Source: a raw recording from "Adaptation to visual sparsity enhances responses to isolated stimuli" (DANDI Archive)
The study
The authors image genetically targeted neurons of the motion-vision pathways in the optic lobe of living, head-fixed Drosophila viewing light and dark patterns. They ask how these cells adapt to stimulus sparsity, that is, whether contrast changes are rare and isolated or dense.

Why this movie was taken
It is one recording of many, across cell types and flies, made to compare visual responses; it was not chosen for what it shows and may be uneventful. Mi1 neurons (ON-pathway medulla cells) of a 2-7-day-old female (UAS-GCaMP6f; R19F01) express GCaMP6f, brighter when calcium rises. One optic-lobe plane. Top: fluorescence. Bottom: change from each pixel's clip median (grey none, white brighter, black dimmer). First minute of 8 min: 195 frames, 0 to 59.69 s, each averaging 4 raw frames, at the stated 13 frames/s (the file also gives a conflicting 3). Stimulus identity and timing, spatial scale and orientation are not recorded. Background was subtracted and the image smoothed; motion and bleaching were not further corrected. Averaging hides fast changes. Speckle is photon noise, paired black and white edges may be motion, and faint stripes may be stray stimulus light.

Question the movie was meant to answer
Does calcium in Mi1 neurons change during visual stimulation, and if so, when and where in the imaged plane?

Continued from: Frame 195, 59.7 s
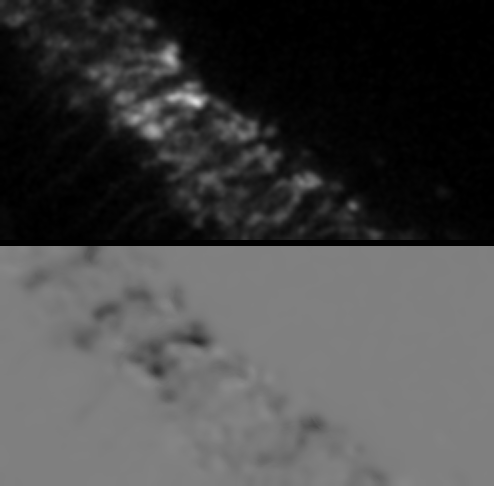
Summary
Mi1 neurons carry the ON signal, one cell per medulla column. In other work, light relieves L1's glutamatergic inhibition, so Mi1 depolarizes and calcium enters (PMC6845231).

Here, patchy activity at the curved-branch end gave way to a brief row-wide rise at 4.0–4.3 s and a fall by 5–6 s. Nine shared responses followed, near 7.4, 13, 20, 25.5, 32, 37.4, 44, 49.6 and 56 s. Each ran along the row in the direction opposite to the one before: toward the curved-branch arbor near 7.4, 20, 32, 44 and 56 s, and away from it near 13, 25.5, 37.4 and 49.6 s, probably following light edges or bars. The front took about 0.2–0.4 s to cross most of the row. Thin neurites joined most rises. Most gains cleared within 1–2 s, as expected from renewed inhibition or adaptation.

Two strips held raised signals at different times: one near the end opposite the curved-branch arbor until about 19 s, and another, at the patch below its median at 0.0 s, from about 13 s on.

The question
Partly answered. Mi1 calcium clearly changes, and where and when are visible: the nine responses occupy most of the row but reach its columns in order. At 31.7 s the end opposite the curved-branch arbor leads and the gain tapers along the row; at 45.2 s that end has fallen while middle columns remain high. Frames at 20.0, 32.0 and 56.3 s show similar progress, and 13.2, 25.2, 37.2 and 49.5 s the reverse. At 16.9 and 59.7 s most columns have recovered. Dependence on the visual stimulus is only inferred, because its timing is missing. Slow tissue drift, largest over the first 25 s, affects fine contrasts, and the conflicting frame rate could stretch all times about fourfold.

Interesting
1. The responses repeat as a four-part cycle of about 24.3 s: those at 7.4, 13, 20, 25.5 and 32 s recur at 32, 37.4, 44, 49.6 and 56 s with matching directions. In both cycles the response near 20 and 44 s is broad and that near 25.5 and 49.6 s is weakest. This could be four moving stimuli in turn. Moderate to high confidence in the repeat, lower in its cause; test with the remaining seven minutes and the stimulus log.

2. The second strip goes from well below its median at 0.0 s to prominent by 13–17 s, then responds less than its neighbours to most sweeps and fades after about 47 s. Aligning the tissue does not remove the change. It could reflect steady local light, an unusually active cell or near-saturated indicator; a small focal shift may contribute. Low to moderate confidence; test by mapping receptive fields, recording in darkness, and voltage imaging.

3. The curved-branch arbor led the 12.6 s response, stayed low at 37 s, then flared on its own at 51.7 s, two seconds after a sweep. Local drive or adaptation may vary, or focus may shift. Low confidence; test with repeated identical edges, volumetric imaging and varied intervals between contrast changes.

